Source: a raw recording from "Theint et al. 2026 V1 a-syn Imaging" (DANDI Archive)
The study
Lewy body dementias involve alpha-synuclein aggregates in cortical neurons and impaired visual perception. Thy1-jRGECO1a mice were injected in primary visual cortex (V1) with alpha-synuclein pre-formed fibrils, which seed aggregates, or a control solution, then imaged awake through a cranial window over the following months. The study asks how this pathology affects spontaneous and visually evoked neuronal activity.

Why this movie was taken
It is one recording of many, not chosen for what it shows. Mouse 973, awake and head-fixed, faces a black screen 3 months after injection; no stimulus is given. The file does not say whether it received fibrils or control. Two-photon imaging of upper-layer V1 shows jRGECO1a, a red calcium indicator that brightens in neurons and their processes when they fire; aggregates are not reported. Left: fluorescence (grayscale, fixed contrast). Right: the same field as dF/F, the rise above each pixel's 30th percentile in this clip, black 0% to white +60%, smoothed, dim pixels damped; faint flickering grain is photon noise. Pixels 1.1 µm. The clip runs 0 to 59.6 s in 150 frames, 0.4 s apart, each averaging 4 raw frames (10 Hz), so fast events are blurred. It is an excerpt (raw frames 2330-2929 of 3000). Frames are rigidly aligned; motion in depth remains and bleaching is uncorrected.

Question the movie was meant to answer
Without visual stimulation, which parts of the field change in fluorescence, when, how strongly, and singly or together?

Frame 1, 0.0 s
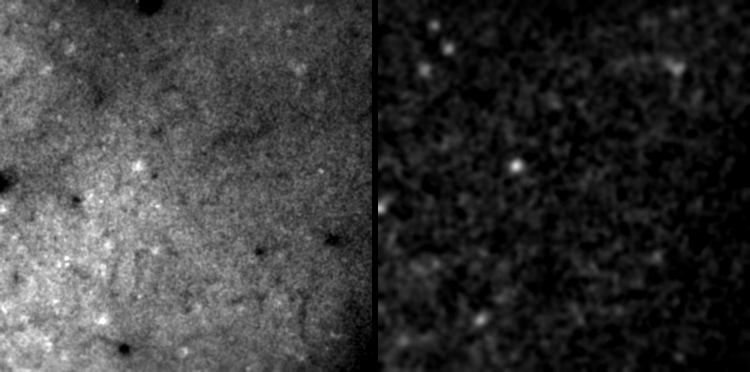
This is upper-layer V1 in an awake mouse, where excitatory neurons sit in a dense mesh of dendrites and axons. The Thy1 promoter drives jRGECO1a mostly in projection neurons (PMC6181368). When such a cell fires, calcium enters through voltage-gated channels, binds the sensor and brightens it, and the signal fades as calcium is cleared. In anaesthetised V1 of these transgenic lines the signal halves in roughly 110 to 180 ms (PMC6181368), so a brief burst can come and go within one 0.4 s step, and a signal lasting several steps implies continued firing. The diffuse glow is mostly neuropil, and the dark round gaps are probably blood vessels, which carry no indicator.

With only a black screen, activity should come from recurrent circuits, ongoing thalamic input and arousal or movement. Seeded alpha-synuclein could alter this balance, but this animal's treatment is unknown, so the clip cannot show a disease effect.

At the start the network is sparsely active. One compact, roughly soma-sized source left of centre is clearly raised, and it is also bright in raw fluorescence. Weaker sources include three neighbours in one corner, one near the opposite upper edge, and others in the lower left and at the left border. They are probably cell bodies or thick dendrites cut in cross-section. The surrounding neuropil stays near baseline, so no field-wide event is under way. Calcium may still be decaying from firing before the clip began.

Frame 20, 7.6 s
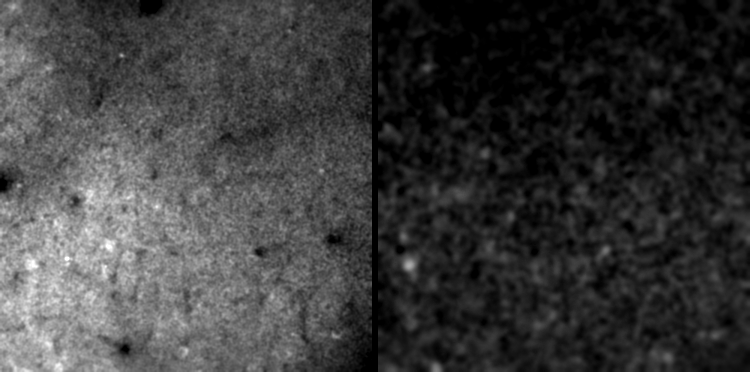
The network keeps firing sparsely, with different neurons taking turns, and is interrupted by one field-wide low. The cell left of centre that was strong at the start flares to the +60% limit at 0.4 s and is back near baseline by 1.2 s, when a few sources in the right half are raised instead. At 5.2 s a different source near that first cell flares, and by now the clearest one is in the lower left. This rotation fits brief, mostly independent spike bursts followed by calcium clearance. Members of the upper-left trio recur: two are raised together at 0.4 and 2.4 s, one stands out at 5.2 s, and both are raised again, unequally, at 6.4 s. They may share input, but a few coincidences cannot establish that.

The neuropil falls by about 16% from 3.2 to 4.4 s, leaving almost no cell above baseline, and recovers in a single step at 4.8 s. Tiny bright points that never flash keep their brightness throughout, so the tissue has not dimmed uniformly or left the focal plane. The low is therefore probably a real fall in neuropil calcium, as a pause in shared axonal and dendritic input would produce, perhaps with a change in arousal. In other V1 work neuropil signals are likewise far more coherent across the field than pairs of cells are (PMC5519560).

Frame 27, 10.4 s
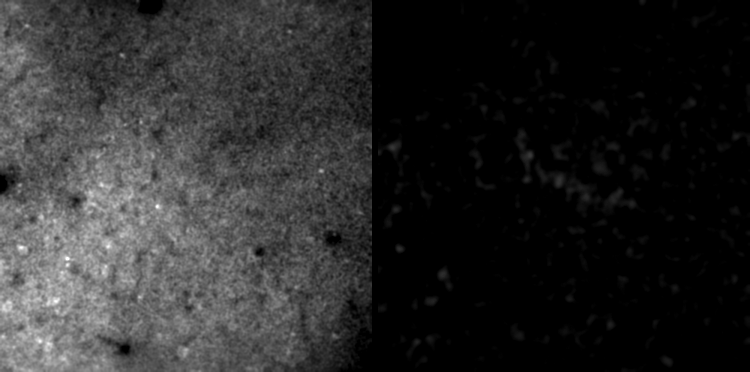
A burst of activity passes through the local network, followed by a field-wide low. The neuropil is diffusely raised at 8.0 s, and by 8.4 s three well-separated neurons flare: one left of centre, one at the left border, which reaches the +60% limit, and one in the lower half. All three are dimmer by 8.8 s, when two neighbours just below the first are bright. The upper neighbour peaks at the limit at 9.2 s, joined by another cell toward the centre, and is still strong at 9.6 s, while its partner is back near baseline. In raw fluorescence it forms a ring, as expected for a soma whose nucleus excludes the indicator, so at least this source is a cell body. The staggered order suggests shared excitatory drive with separate spike timing, but not a traced chain of connections.

The background falls in steps from 8.8 s while these cells are still firing, so local bursts outlast the shared signal. At 10.0 s almost nothing exceeds baseline except a trace in that soma, and the neuropil begins to recover by 10.4 s. Calcium clearance after reduced input probably explains this second dip, since the steady bright points do not dim with the neuropil.

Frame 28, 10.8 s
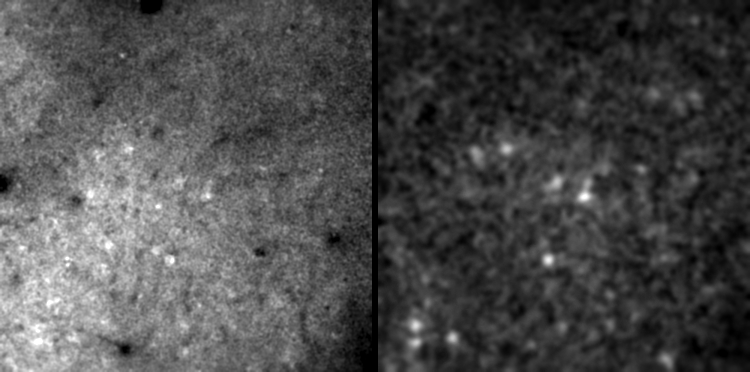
The network rebounds from the low, with a diffuse rise and firing-like signals in many scattered neurons. The neuropil had already begun to recover at 10.4 s, still below baseline, and now lifts across nearly the whole field, about 14% in one step. Above it stand a close pair of sources and a neighbour near the centre, two more above and to their left, a single cell just below centre, a lower-left cluster of three and one near the lower right edge. The cell below centre is a ring in raw fluorescence, so it is a soma. Renewed shared input, perhaps from an arousal change, probably recruited this subset of neurons, since most of the tissue rises only modestly.

At 10.4 s the raw image held mainly tiny points and several soma-like rings now appear at once. That is what renewed calcium would do, because active somata and neuropil brighten while calcium-insensitive points stay the same. The points keep their brightness across the low and the rebound, so a return to focus is a poor explanation. The recruited cells rise together only to within the 0.4 s sampling, which says nothing about spike-level synchrony.

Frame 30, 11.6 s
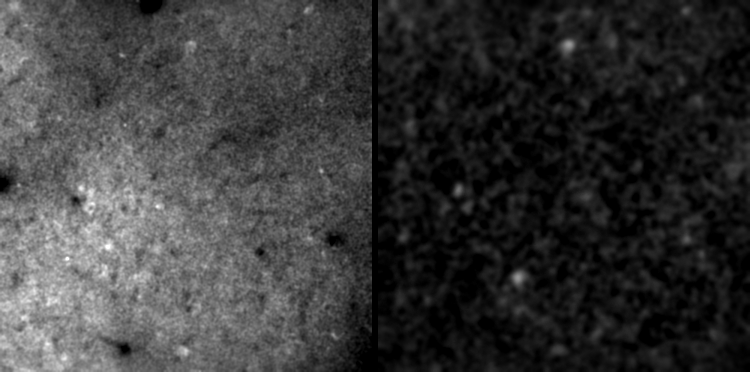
The rebound collapses within one 0.4 s step, leaving a few different neurons to signal above a background near its usual level. By 11.2 s the neuropil is back near baseline, the ring-shaped soma below centre has faded into it, and the lower-left cluster is almost gone. Only the brightest source near the centre persists, much weaker. By 11.6 s it too has faded, while a cell near the upper edge, a close pair left of centre and a cell in the lower half are modestly raised. The upper one also appears in raw fluorescence as a pale soma-sized body.

Brief bursts, followed by calcium clearance and firing in other cells, would produce this turnover. With half-decay times of 110 to 180 ms in these transgenic lines (PMC6181368), most of a transient is gone after 0.4 s, so the simultaneous loss needs only that the recruited cells stopped firing at about the same time. That fits a short pulse of shared input at 10.8 s rather than sustained drive.

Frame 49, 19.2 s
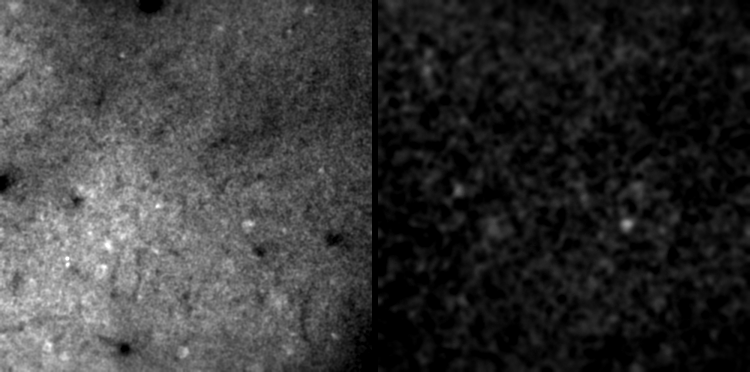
The network stays sparsely active, with a few neurons bursting in turn, though some now clearly recur. The upper member of the close pair left of centre, modest at 11.6 s, signals at 12.4 s, flares at 14.0 to 14.4 s, is lost by 15.2 s and is faintly raised again by 19.2 s, as expected for repeated bursts separated by calcium clearance. The cell left of centre that was strongest at the start fires again at 16.4 s, near the +60% limit, and is still raised at 16.8 s. A cell right of centre signals at 15.2 s and is the strongest at 19.2 s. A ring-shaped soma in the lower half stays raised from 17.6 to 18.4 s, so it probably keeps firing, and is gone by 19.2 s. A cell near the upper edge overtakes it at 18.4 s.

At 14.0 s an elongated signal at the lower left border is probably a dendrite. The neuropil rises mainly in the upper left at 12.8 s, so background changes are not always field-wide.

Static tissue detail is much the same at 11.6 and 19.2 s. It departs slightly around 14.0 to 14.8 s, when the steady bright points also dim a little, so a small depth shift may colour those frames but not the whole interval.

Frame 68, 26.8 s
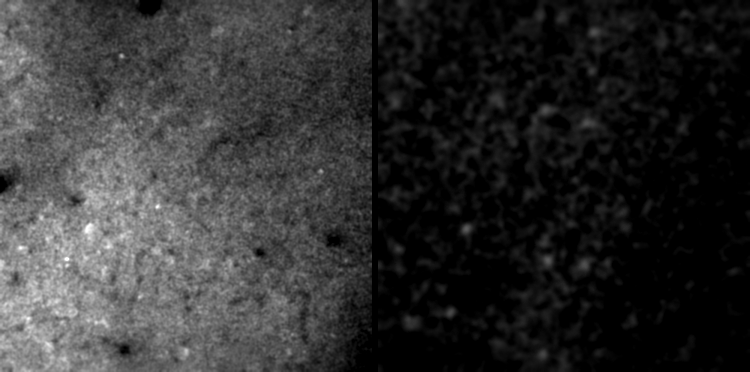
The network goes through a stronger episode of activity, returns to sparse firing and then falls into a deep shared low. By 20.4 s the neuropil is raised across the field and an upper-left cell is active. At 21.6 s the background is highest toward the left. That cell has been raised for four steps, implying sustained firing, and now shows short extensions that may be dendrites, alongside a column of sources left of centre that peaks at 22.0 s. A source at the lower left border exceeds the +60% display limit, probably from a strong burst, and declines stepwise until 22.8 s, while the upper-left cell is lost in one step, as abrupt silencing allows.

Shared input may have lifted the neuropil, but cells and background then separate. At 24.4 s the neuropil is near or below baseline, yet several cells stand out, including the upper member of the pair left of centre, also raised at 19.2 and 21.6 s. At 24.8 to 25.2 s a lower-left pair reaches the limit.

At 26.0 to 26.4 s nearly every signal disappears and the neuropil lies about 15% below its 24.8 s level, as low as at 4.4 s. The steady bright points persist, so this is probably another lapse of shared input. By 26.8 s the background partly recovers, with only weak sources, including a neighbour just below that cell.

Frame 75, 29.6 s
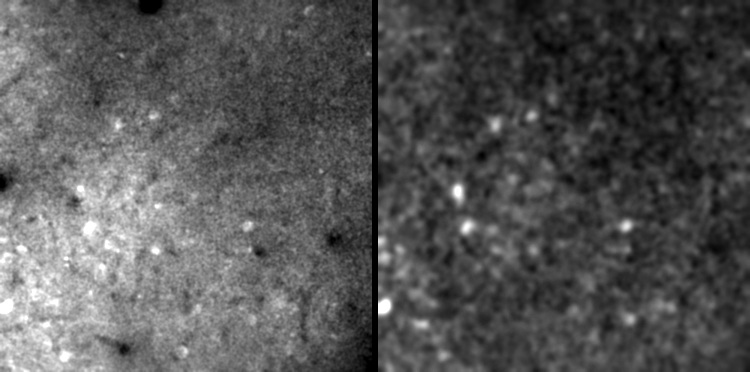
The network dips and then recruits more neurons in the strongest shared episode so far. The background falls through 27.6 to 28.0 s, yet a source at the lower left border, first raised at 27.2 s, keeps signalling, so local firing continues through the dip. At 28.4 s the neuropil rises about 12% in one step and cells join at different times: one right of centre and others near the bottom by 28.8 s, then a strong cell left of centre at 29.2 s, then two of its neighbours at 29.6 s, while the border source flares again. Several reach the +60% limit, and the neuropil climbs to its highest level yet. Renewed shared input with staggered spike bursts could produce this.

A pair above and left of centre strengthens from faint at 28.0 s and stays raised at 29.6 s, which needs repeated firing given the indicator's fast decay. By contrast, the strong cell of 29.2 s is nearly gone one step later, as expected for a single burst that ended. Raw fluorescence also shows more soma-like bodies than at 26.8 s. Active somata would do this, though a slight depth change near 28.8 s may add to it.

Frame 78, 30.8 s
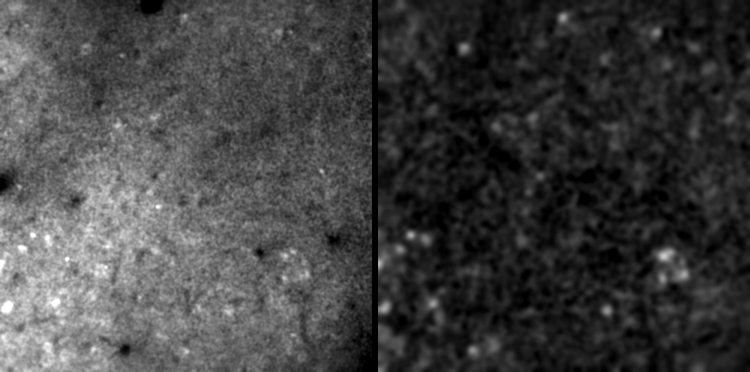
The strongest shared episode subsides, though the neuropil remains above baseline, and different neurons take over. Cells active at 29.6 s fade at different rates. The pair above and left of centre and the source at the lower left border weaken stepwise through 30.4 s, so they probably keep firing at a declining rate. The lower of the two strong neighbours left of centre drops by more than half and the cell right of centre weakens by 30.0 s, while the upper neighbour lasts one step longer. The neuropil holds its peak at 30.0 s, most strongly in the lower half, then eases across the field by about 6% up to 30.8 s.

At 30.8 s a tight group of small sources brightens together in the lower right. It is wider than a single soma here, so it is probably several adjacent cells or dendrites sharing input, or branches of one neuron. One member sits where a cell also flared at 24.8 to 25.2 s, so at least part of the group is a recurring source. Fine tissue structure is slightly displaced at both times, so a small depth shift may have helped reveal the group, and its common onset does not prove synchronous firing.

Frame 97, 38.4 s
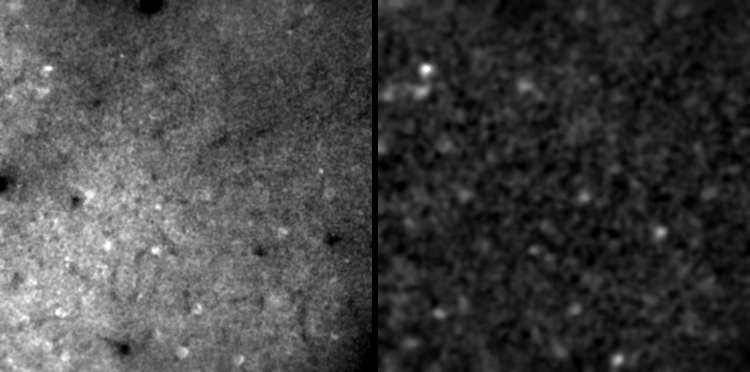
The network passes through two brief lows, rebounds and resumes sparse firing. By 32.0 s the neuropil is near or below baseline and the lower-right group has almost gone, yet a cell left of centre and an adjacent pair below it still stand out, so these neurons fire without shared drive. The background recovers at 32.8 s, is most raised in the lower half at 33.2 s, and falls again by 34.4 s, when almost nothing exceeds baseline. This dip is shallower and shorter than those near 4, 10 and 26 s, and reduced shared input followed by calcium clearance could explain it. One pale soma near the bottom stays recognisable from 32.0 to 38.4 s, which argues against a large focal shift.

At 34.8 s the neuropil jumps back by about 12% and many cells join in the same step, led by one left of centre, with a cell right of centre strong by 35.2 s. An upper-left neuron then flares near the +60% limit at 35.6 s, fades by 37.2 s and flares again at 38.0 to 38.4 s with neighbours just below it, over a modestly raised neuropil. It is the same cell that was active from 20.4 to 21.6 s. A ring-shaped soma in the lower half is raised at 36.0 s, lost at 37.2 s and weakly raised again at 38.4 s. The upper-left grouping suggests shared input or branches of one neuron, rather than network-wide recruitment.

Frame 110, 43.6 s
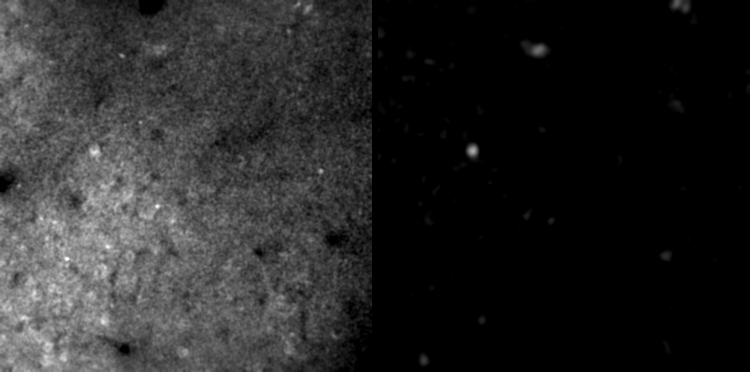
The network fires sparsely, briefly recruits a wide group, then falls into another field-wide low. The upper-left group has nearly gone by 39.2 s, and a ring-shaped soma in the lower half is raised again at 40.0 s. A cell at the upper edge appears at 40.0 s, peaks at 40.4 s, sags by 41.2 s and is strong again at 42.0 to 42.4 s, as two bouts of firing would produce. At 42.0 s a cell right of and below centre reaches the +60% limit and two in the lower right are strong, although the lower-left neuropil is below baseline, so drive may be uneven across the field.

At 42.4 s the neuropil lifts everywhere, about 9% in one step, and cells across the whole field join, including several in the upper left. At 42.8 s a lower-left cluster stands out, seen as several rings in raw fluorescence and so probably adjacent somata sharing input. By 43.6 s these are lost and the background has collapsed, leaving mainly one cell left of centre, first raised at 43.2 s, and two upper sources.

Static tissue detail changes most in this clip so far from 40.4 to 42.4 s, while the main vessels stay in place. A small depth shift therefore probably affects which somata are seen then, but the upper-edge cell's rise and fall within that time still points to calcium.

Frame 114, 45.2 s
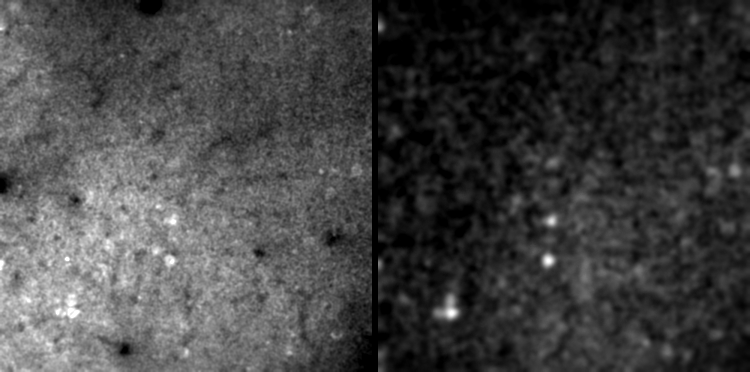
The network reaches near silence in this signal, then re-engages over about a second, first in a few cells and then widely. At 44.0 s almost nothing exceeds baseline, and the cell left of centre that was strong at 43.6 s is lost in one step, as the fast clearance in this transgenic line allows. By 44.4 s a lower-left cluster, sources near the left border and a cell near the centre are raised while the neuropil, still below baseline, has only begun to recover. It lifts above baseline across the field at 44.8 s, as shared input would produce. The early cells may simply be more sensitive to the same returning drive.

Two cells near the centre then build up to 45.2 s, the lower one, a ring in raw fluorescence at 44.8 s and so a soma, joining one step later. The lower-left cluster also strengthens, probably by repeated firing, while a cell to the right of the pair appears only at 44.8 s. Somatic rings reappear in raw fluorescence from 44.4 s, but the steady bright points do not change with them, so the continued, uneven growth of these cells reflects real calcium rises.

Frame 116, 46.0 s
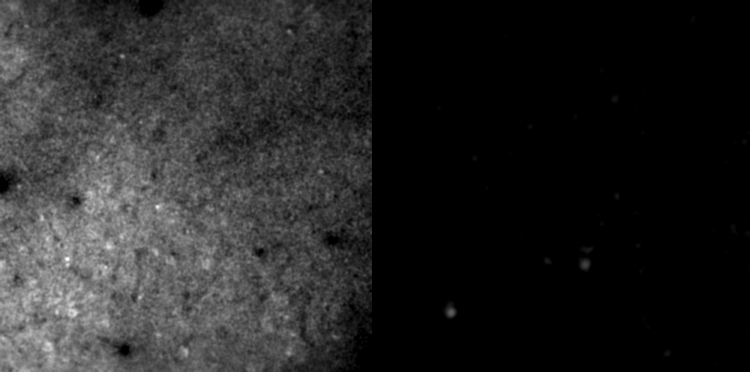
The network changes over individual cells once more, then loses nearly all signal in one step. At 45.6 s the ring-shaped soma below centre and the lower-left cluster stay strong, consistent with continued firing. The upper cell of the central pair has dropped out, while a cell just right of that soma flares, as does a ring-shaped soma near the upper right edge. The neuropil is already easing, so these bursts do not follow the shared background.

By 46.0 s the neuropil has fallen about 12% and is below baseline everywhere. Only weak remnants persist in the lower-left cluster, the newly flared cell and, barely, the soma beside it. With half-decay times of 110 to 180 ms (PMC6181368), about a tenth to a fifth of a transient should remain after 0.4 s, so a fall this fast is possible if firing and shared input stopped together. Raw fluorescence dims in neuropil and somata, but the steady bright points keep their brightness, which argues against a depth shift or general dimming. The remnants mark the cells that were firing hardest one step earlier. Calcium imaging cannot show that every neuron is silent, but the shared drive has clearly lapsed.

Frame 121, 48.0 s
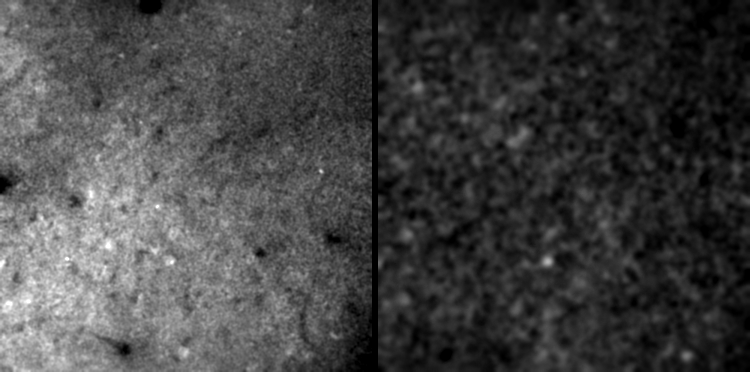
The network stays mostly in its low, interrupted by one strong burst, then regains a field-wide signal. At 46.4 s the lower-left cell that survived the last collapse brightens to the +60% limit and appears as a bright soma in raw fluorescence, while the neuropil around it stays near or below baseline. A local spike burst is the likeliest cause, since a common brightening would have lifted its surroundings too. It is much weaker by 46.8 s, when two upper cells and the upper-left neuropil are modestly raised, so input may be regionally uneven.

Nearly everything is lost again at 47.2 s, which brief bursts and a second lapse of shared input would produce, since the steady bright points hold their brightness. The background recovers faintly at 47.6 s, mainly in the lower right, then lifts everywhere at 48.0 s, probably with renewed shared input. Only the soma below centre, last active around 45.6 s, clearly exceeds it, with a weak pair above and left of centre, so this rise strongly recruits few neurons.

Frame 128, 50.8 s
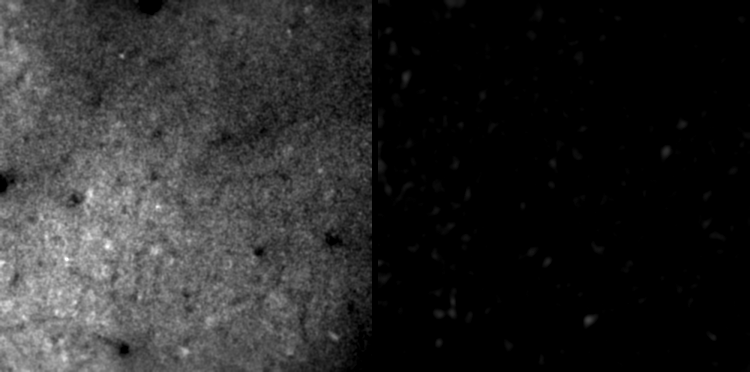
The network resumes sparse firing, with neighbouring cells active in overlapping turns, then loses nearly all signal in one step. The soma below centre fades at 48.4 s, while others signal at 48.8 s, including one just above it and one near the left border. It is strong again at 49.6 and 50.0 s and weaker by 50.4 s, as a renewed burst and calcium clearance would produce.

Two adjacent lower-left cells hand over activity: one leads at 49.6 s, both are strong at 50.0 s, and mainly the second remains at 50.4 s. They may share input but fire with separate timing. At 49.6 s the neuropil is raised mainly in the upper half, so these lower cells do not simply follow their background.

By 50.8 s the neuropil has dropped about 12%, below baseline everywhere, and even the bottom cell, strong one step earlier, is only a remnant at about a quarter of its signal. Clearance in this transgenic line is fast enough for that, so the likeliest reading is that shared input stopped while the individual bursts were also ending. Vessels stay in place and the steady bright points do not dim, which leaves little room for a depth shift.

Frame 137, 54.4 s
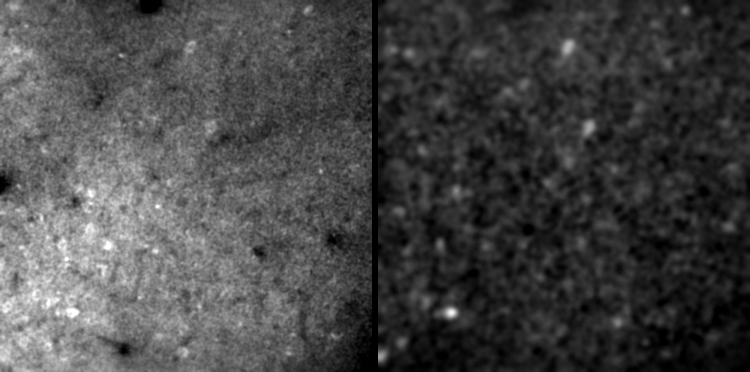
The network climbs out of the low in short, unequal bursts and ends in a field-wide rise. At 51.2 s a lower-left cluster and a soma below and left of centre flare while the neuropil, though starting to recover, is still at or below baseline, so local firing is already strong before the shared rise. By 52.0 s these cells are lost. Different cells then signal singly: one above and left of centre with one near the bottom at 52.4 s, weaker ones left of centre and in the lower right at 52.8 s, and another left of centre at 53.6 s, separated by a low at 53.2 s. Between these the neuropil moves by only a few percent, slightly more on the right at 52.0 s, above at 52.8 s and on the left at 53.6 s, so uneven input is possible but weakly supported.

At 54.0 s the neuropil lifts everywhere and many cells join in the same step, led by a lower-left cell that reaches the +60% limit and stays strong at 54.4 s, when two upper cells also stand clearly above the background. That lower-left cell is a close neighbour of the one strongest at 51.2 s, extending the turn-taking there. Renewed shared input could recruit these cells. Somatic rings reappear in raw fluorescence as they brighten, as expected of active cell bodies.

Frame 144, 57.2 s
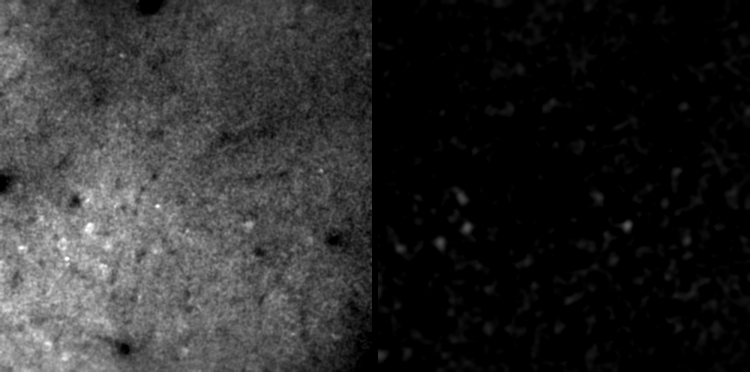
The network's shared rise ends and sparse firing continues over a falling background. At 54.8 s the neuropil drops on the right, yet the topmost upper cell stays strong and a source in the upper-left corner flares. By 55.2 s the neuropil is diffusely raised again while that upper cell is nearly lost, so cells and background separate. The corner source instead stays weakly raised until 56.4 s, which needs some continued firing.

By 56.0 s the shared signal has gone, and different cells signal singly, first a soma below and left of centre. At 56.4 s the lower-left cell of 54.4 s flares again as a ring, then is lost in one step. A cell left of centre holds its signal from 56.4 to 57.2 s as the neuropil sinks, favouring real local firing. A cell right of centre appears at 56.4 s, vanishes and returns at 57.2 s in both raw fluorescence and dF/F. Two short bursts would do this with an indicator that clears within one step, although these weak signals leave a small contribution from movement possible.

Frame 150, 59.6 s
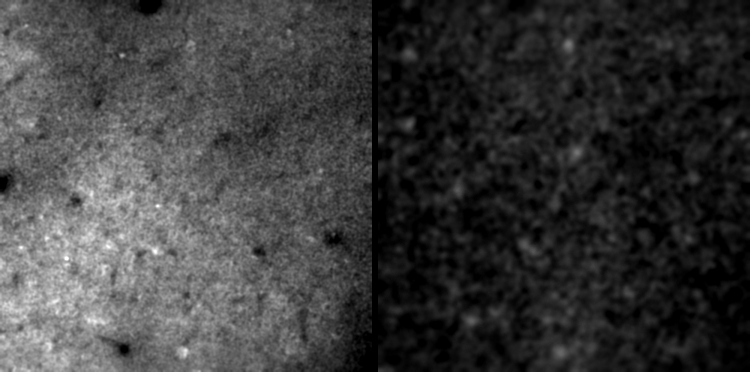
The network fires one last clear local burst, falls into a low lasting about a second, and ends the clip in a diffuse rise. At 57.6 s the cell left of centre, already raised at 57.2 s, and the cell right of centre both flare, while the neuropil lifts mainly in the upper half and not around the right-hand cell. That cell stays strong at 58.0 s after its partner is lost, and is weakly raised again at 58.8 s within the low. This favours real bursts there, with its return at 57.2 s the start of firing.

From 58.4 to 59.2 s almost nothing exceeds baseline, and the neuropil sits about 10% below its 57.6 s level. The low lasts three steps, far longer than the indicator's decay, so it probably reflects a sustained lapse of shared input, and the steady bright points show no matching loss. At 59.6 s the neuropil lifts everywhere by about 16% within one step, with only weak cells above it. Renewed input could explain this, and the clip ends before its decay can be followed.

